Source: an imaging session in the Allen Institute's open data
# A repeated film quiets inhibitory cells at the surface of visual cortex and lifts those beneath

A mouse watched the same 81-second film twenty times in a row. Its inhibitory neurons reported the scenes about as well at the end as at the start, but the balance among them changed. Near the surface of primary visual cortex, between a third and a half of the cells gradually became less active. Two hundred micrometres down, three quarters became more active. When different films returned, the superficial cells recovered within seconds, while most of the deep cells gave back only part of their gain. A small group gave back all of it, and during the repeats appeared to mirror the superficial cells even from second to second.

Inhibition here seems to carry two things at once: what is on the screen, and how often it has been seen lately. The evidence comes from one session in one mouse, with one repeated film and one return to new material. Familiarity is the best reading of it, but is not proven.

## The circuit and the experiment

Other work has shown that cortical inhibitory neurons divide their labour. Parvalbumin cells inhibit the cell bodies of excitatory neurons, and somatostatin cells inhibit their dendrites. VIP cells mainly inhibit somatostatin cells, which inhibit them in return. Layer 1, at the surface, holds its own types, including NDNF cells, which sit among the fibres bringing feedback from other areas. Because these classes inhibit one another, a change in one can move another the opposite way.

In this five-month-old male mouse, all classes of inhibitory neuron were targeted with the calcium indicator jGCaMP8s. A two-photon microscope followed 499 cell bodies in eight planes, each 400 µm wide, about eleven times a second. The planes lay 37 to 306 µm deep, roughly from layer 1 to the bottom of layer 2/3, so "deep" here still means the upper cortex. The cells' molecular classes are unknown, so every class name attached to them below is a guess.

The session belongs to the passive viewing stage of a learning study, with no task. The head-fixed mouse was free to run on a disc and did so 71% of the time. It saw 28 films once each over 26 minutes, then the repeated film for 27 minutes, then 27 further films once each over 24 minutes. "New" here means not shown earlier that day. The films themselves were not available, so the content of the scenes is unknown. The logged film times ran two seconds ahead of the cells' responses throughout and are shifted to match.

"Signal" means a cell's fluorescence after subtracting the glow of the surrounding axons and dendrites, called neuropil. Percentage changes include resting fluorescence and are not changes in firing rate. Changes across showings are given with the immediate effect of running removed.

## Repetition moves shallow and deep cells in opposite directions

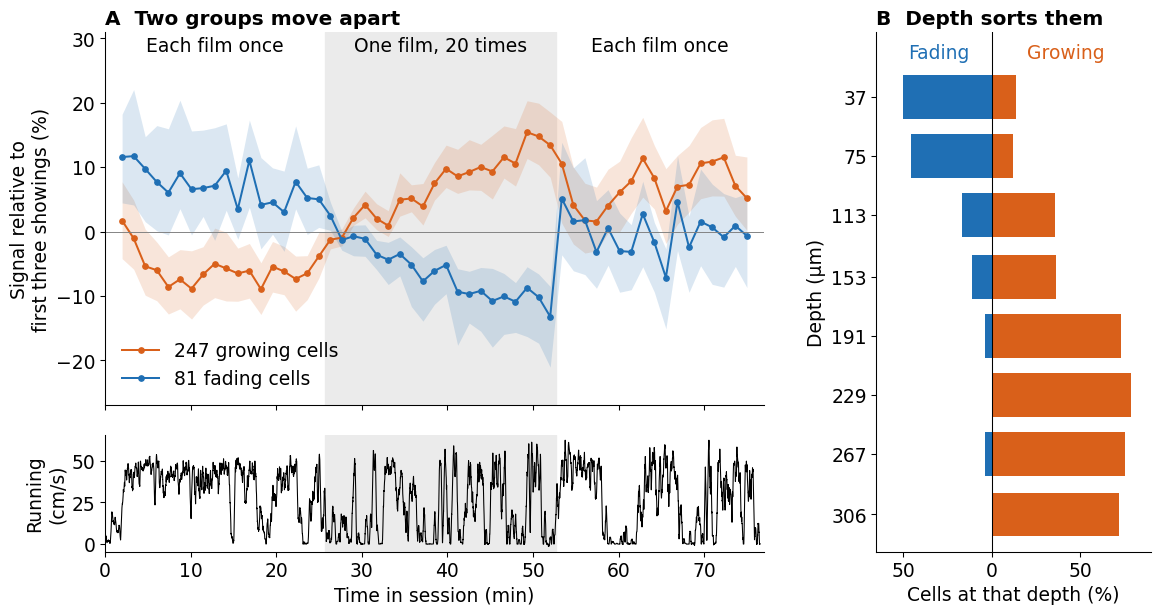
*A: median signal of the two groups, with the middle half of the cells shaded, and running speed below. B: the share of cells fading or growing at each depth.*

Two thirds of the cells changed steadily over the twenty showings. In 81 cells (16%) the signal faded, by a median of 11% from the first three showings to the last three. In 247 cells (49%) it grew, by a median of 14%. The two groups are the ends of a continuum, and 171 cells between them had no clear trend. The borders are soft: other ways of allowing for running count about 50 to 70 cells as fading.

Depth predicted the direction. In the two planes at 37 and 75 µm, 47% of cells faded and 13% grew. From 191 µm down, 75% grew and only 4 of 244 faded. The planes in between were mixed, and neighbours could disagree: 33 of the fading cells had a growing cell within 50 µm in the same plane.

Running does not explain the split. At matched moments of the film with the mouse standing still, the fading cells lost 9% between the first and last seven showings, and the growing cells gained 10%. With the mouse running, the figures were 6% and 10%. The focal planes ended the session within 1.5 µm of where they began, and both trends were present without neuropil subtraction.

Elapsed time explains a part. The fading cells were already declining by about 0.2% a minute before the repeats, compared with 0.5% during them and almost nothing afterwards. The growing cells fell by about 10% early in the session and then levelled off. They rose by 0.66% a minute during the repeats, but also crept up by 0.24% a minute during the final films, so drift could account for a third of their growth. The deep neuropil brightened by about 5% across the repeats as well. That is expected if it contains the processes of growing cells, but a slow optical change could contribute, since the four deep planes were imaged with a separate beam.

Opposite effects of experience on inhibitory classes are known from other work. As a grating becomes familiar over days, somatostatin cells in layer 4 of visual cortex become more active and parvalbumin cells less so (Hayden et al., 2021, PMC8287992). VIP cells are driven by novel images and suppressed by familiar ones (Garrett et al., 2020, PMC7043888). In auditory cortex, layer 1 NDNF cells respond less after sounds are repeated without predicting anything (Abs et al., 2018, PMC6226614). The fading cells are therefore plausibly NDNF and VIP cells. This session suggests that such a divergence can develop within half an hour, without reward. The growing group, at three quarters of the deep cells, is probably too large to consist of somatostatin cells alone. It likely includes parvalbumin cells, which would differ from the result in layer 4 over days.

## New films undo the fading and part of the growth

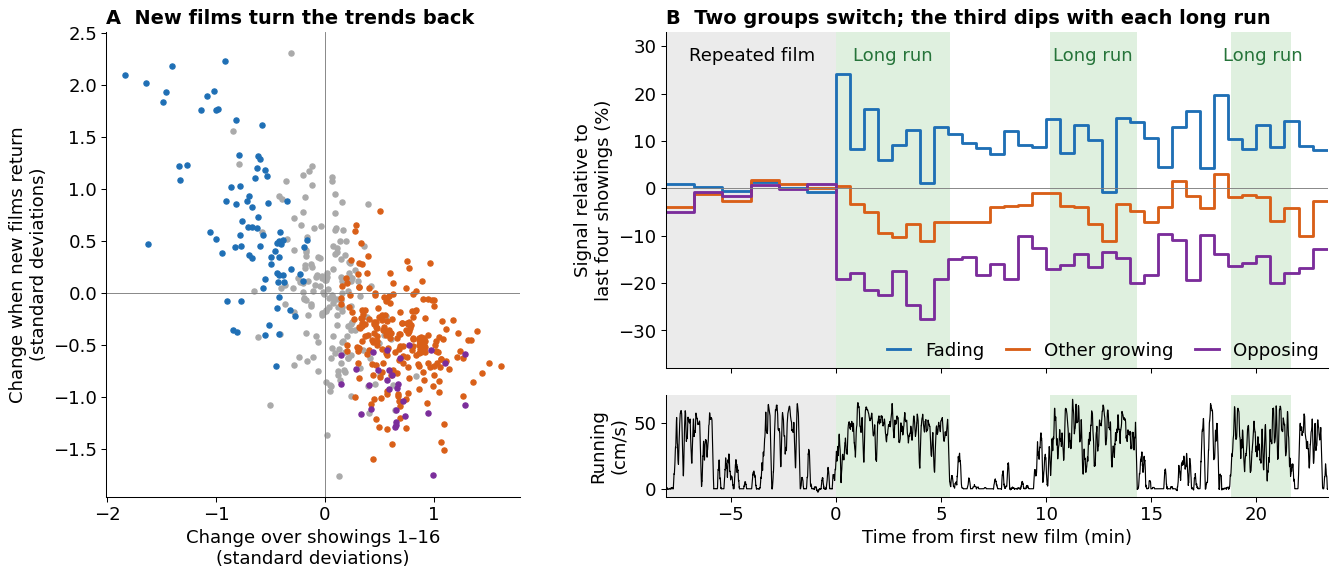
*A: each dot is a cell, with changes measured against its own variability. Colours are as in B, with grey for no trend. B: median signals for each of the last six showings and then every 40 seconds, with running speed below. Purple marks the subgroup described in the next section.*

The strongest argument against simple drift is what happened when the repeats ended. Over the next five minutes, 85% of the fading cells went up and 91% of the growing cells went down. A cell's trend over the first sixteen showings predicted its step between the last four showings and the new films, with a correlation of −0.74. The relation held among cells in the same plane (−0.65), and after allowing for the slow effect of running described below. At points more than five minutes from the switch, the same comparison was never below −0.12 and was usually positive: cells tended to carry on in the direction they had been going.

The fading cells recovered abruptly. In the first ten seconds of new film they stood 25% above their level in the last four showings, a jump that none of the previous ten restarts of the repeated film had produced. Their favourite scenes in the old film could still briefly drive them that high, but now the rise lasted. They averaged 11% higher over the remaining 24 minutes, which brought them back to about their level when the repeats began. The recovery was about 10% in both stillness and running.

Cells that recover within seconds, with no rest, cannot simply have been exhausted or bleached. More probably, the inputs carrying that particular film had weakened, or the film had come to recruit inhibition onto them. A surge of arousal at the switch, or a difference in content between the films, could account for some of the effect. The pupil was not measured in these data, and the old film was never shown again.

Most growing cells reversed only partly. Over the final films they averaged about 5% below their late repeat level (2% during stillness and 8% during running), giving back roughly a third of their gain.

These cells also sank by 9% in the two to four minutes after the switch and later climbed again, but that slow swing largely followed the mouse's behaviour. The switch coincided with the start of a five-minute run, which raised the average speed from 18 to 43 cm/s, and two later long runs brought similar dips of 6–7%. Throughout the final films, the more the mouse had run in the preceding couple of minutes, the lower these cells stood (correlation −0.7). The deep neuropil dimmed in the same way. A slow neuromodulatory change could do this, but so could blood vessels, which alter measured fluorescence as they widen and narrow (Yogesh et al., 2025, PMC12119086).

## A small group opposes the fading cells from moment to moment

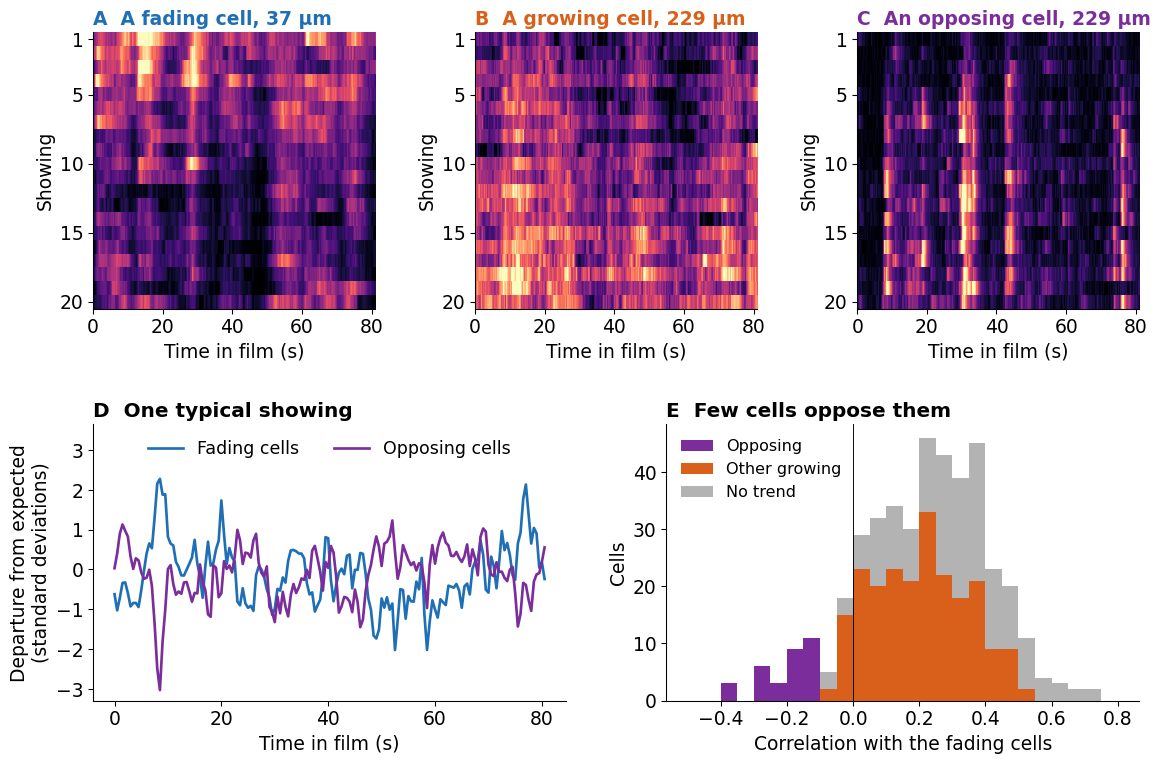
*A–C: three strong examples, one row per showing, with brighter colour for more signal. D: the two groups' fluctuations after the effects of film, running and slow trend are removed. E: how each of the other cells correlates with the fading cells' fluctuations.*

Most of these inhibitory cells fluctuated together. Once the average film response was removed, a pair of cells correlated at 0.24 on average. With running and the slow trend also removed, 0.11 remained. This coupling was spatially broad, falling only from 0.17 between near neighbours to 0.12 between cells more than 300 µm apart in a plane. The fading cells formed a tighter group (0.23 among themselves) than the growing cells (0.10).

Opposite slow trends did not generally mean opposite fast activity. As a group, most growing cells rose and fell with the fading cells, at a correlation of 0.56. This argues against a simple seesaw between surface and depth.

Thirty-two cells at the tail of the distribution were the exception, each correlating below −0.1 with the fading group, where chance typically produced two and seldom more than eleven. Opposing cells picked from half of the showings still opposed the fading group in the other half, with group correlations of −0.42 and −0.46 for the two ways round. The opposition was present in both stillness and running.

These cells shared other traits. Twenty-nine of the 32 grew with repetition, and they were scattered among the other growing cells. They followed the film more faithfully than other cells, with a correlation between single showings of 0.59 against 0.43. Running explained no more than 5% of their variance, against 17% in the rest. Their growth was concentrated in particular scenes, ranging from about 9% to 31% across the film, whereas the other growing cells rose nearly evenly, by 12% to 19%. Unlike those cells, they lost their whole gain with the first new film, and averaged 17% lower for the rest of the session (7% without neuropil subtraction).

Somatostatin cells are the natural guess. They and VIP cells inhibit each other and prefer opposite ranges of contrast (Millman et al., 2020, PMC7591255), and they also inhibit layer 1 NDNF cells (Abs et al., 2018). If repetition strengthened their response to particular scenes, they could press the superficial cells down and release them as soon as the scenes changed.

Three results limit that story. The scenes in which the opposing cells grew most were not consistently those in which the fading cells lost most (correlations of −0.52 and −0.07 in two independent pairings of showings). During films shown only once, the two groups were uncorrelated, though shared visual responses may have masked an opposition there. The strength of the opposition also depends on neuropil subtraction. It was −0.48 with the standard subtraction, −0.33 with a weaker one and −0.10 with none, although in that last case the other growing cells stood at +0.70. These cells clearly differ from their neighbours, but correlation cannot show that they inhibit the fading cells.

## The code for the film survives the shift

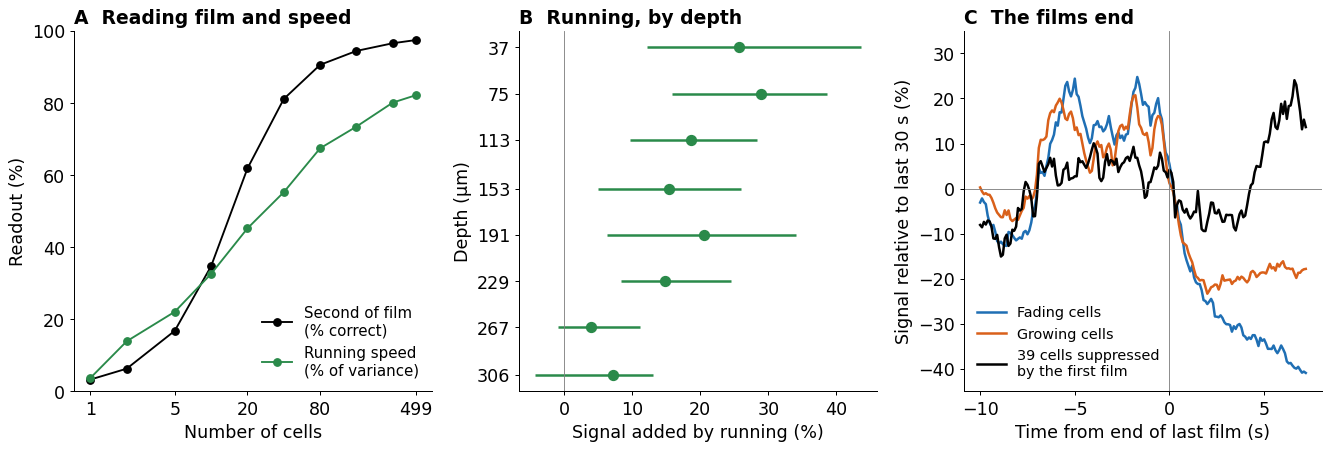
*A: readout from randomly chosen cells, tested on held-out data. B: the effect of running at matched moments of the film, as median and middle half of the cells. C: median signals when the last film ends.*

All 499 cells followed the repeated film more consistently than chance. In the median cell, the film predicted 35% of the variance on held-out showings. Running added 16% and the slow trend only 2%. Repetition thus produced a modest change underneath much larger swings driven by the scenes.

Few cells were needed to tell which of the film's 81 seconds was on the screen, where guessing succeeds 1.2% of the time. Twenty cells gave the right second 62% of the time, 40 cells 81%, 80 cells 91% and the whole population over 97%. The population's average activity managed only 3%, and running speed 2%. The information lay in which cells were active. The local neuropil signals did almost as well as the cell bodies (96%), so the surrounding inhibitory processes probably carry this detail too, though some of their light comes from nearby cell bodies.

A readout built on the first seven showings still identified 95% of the seconds in the last seven. Cells largely kept their preferred scenes while their levels moved. Each interneuron probably pools a somewhat different set of visually tuned excitatory inputs, and repetition may adjust the strength of its response without much altering that mixture.

## Running lifts the superficial cells most

The immediate effect of running was to raise the activity of 379 cells (76%) and lower it in 28 (6%). At matched moments of the film it added a median of 15% to the signal. The effect was 26–29% in the two shallowest planes and only 4–7% in the two deepest. The cells that running suppressed lay mostly at the extremes, with 7 in the top plane and 15 in the bottom two.

Across 49 starts from rest, the population began to rise about half a second before the disc moved. This suggests a central signal of arousal or motor preparation, although small movements could also precede the first step. Twenty cells predicted 45% of the variance in running speed, and the whole population 82%. Running also sharpened the film code: twenty cells identified 69% of the seconds during running, against 53% of the same seconds during stillness.

Broad recruitment during running agrees with earlier findings that VIP, somatostatin and parvalbumin cells all become more active when a mouse runs during visual stimulation (Pakan et al., 2016, PMC5030095). The sign and size of such state effects vary with molecular subtype and track the expression of acetylcholine receptors (Bugeon et al., 2022, PMC9279161). A changing mixture of subtypes could therefore produce the depth profile. Fading cells gained more from running than growing cells did (25% against 11%). Cell by cell, however, coupling to running barely predicted the trend with repetition (rank correlation −0.14), so the two are largely separate properties.

## When the films stop, most cells fall and a few rise

The 53 changes from one new film to the next produced only a small transient. It averaged 3% and peaked within about 0.3 seconds, with 130 cells reliably rising and 7 falling. For cells already driven by moving images, one more cut appears to be a minor event.

The start and end of the whole sequence mattered much more. The first film raised 60% of cells by more than one standard deviation of their activity and suppressed 39 cells (8%) by as much. When the last film ended, presumably leaving a blank screen, the population showed no burst. Over the period two to seven seconds later, the fading cells were down 32% and the growing cells 16%. The mouse stopped running at about that time, but the population fell well below even its level during motionless viewing.

The 39 cells that the first film had suppressed, 76 minutes earlier, went the other way. After a delay of about four seconds they rose, and 31 of them ended above their level during the films, compared with 13% of the other cells. None was a fading cell. They may be held down by visually driven inhibition and released slowly when it stops. Each of these events happened only once, and running was not recorded beyond two seconds after the end, so the delay is tentative.

## What this suggests

In this mouse, the superficial inhibitory cells were most active when the animal ran and the film was new. Repetition favoured deeper cells, through a broad rise in many of them that new films only partly undid, and a scene-specific, fully reversing rise in a few. If the guessed identities are right, a repeated film would bring more somatostatin inhibition onto the dendrites of excitatory neurons, and a new film would quickly lift it. No excitatory neurons were recorded, so that consequence is a hypothesis. Identifying the cells molecularly, and showing the old film again after the new ones, would begin to test it.

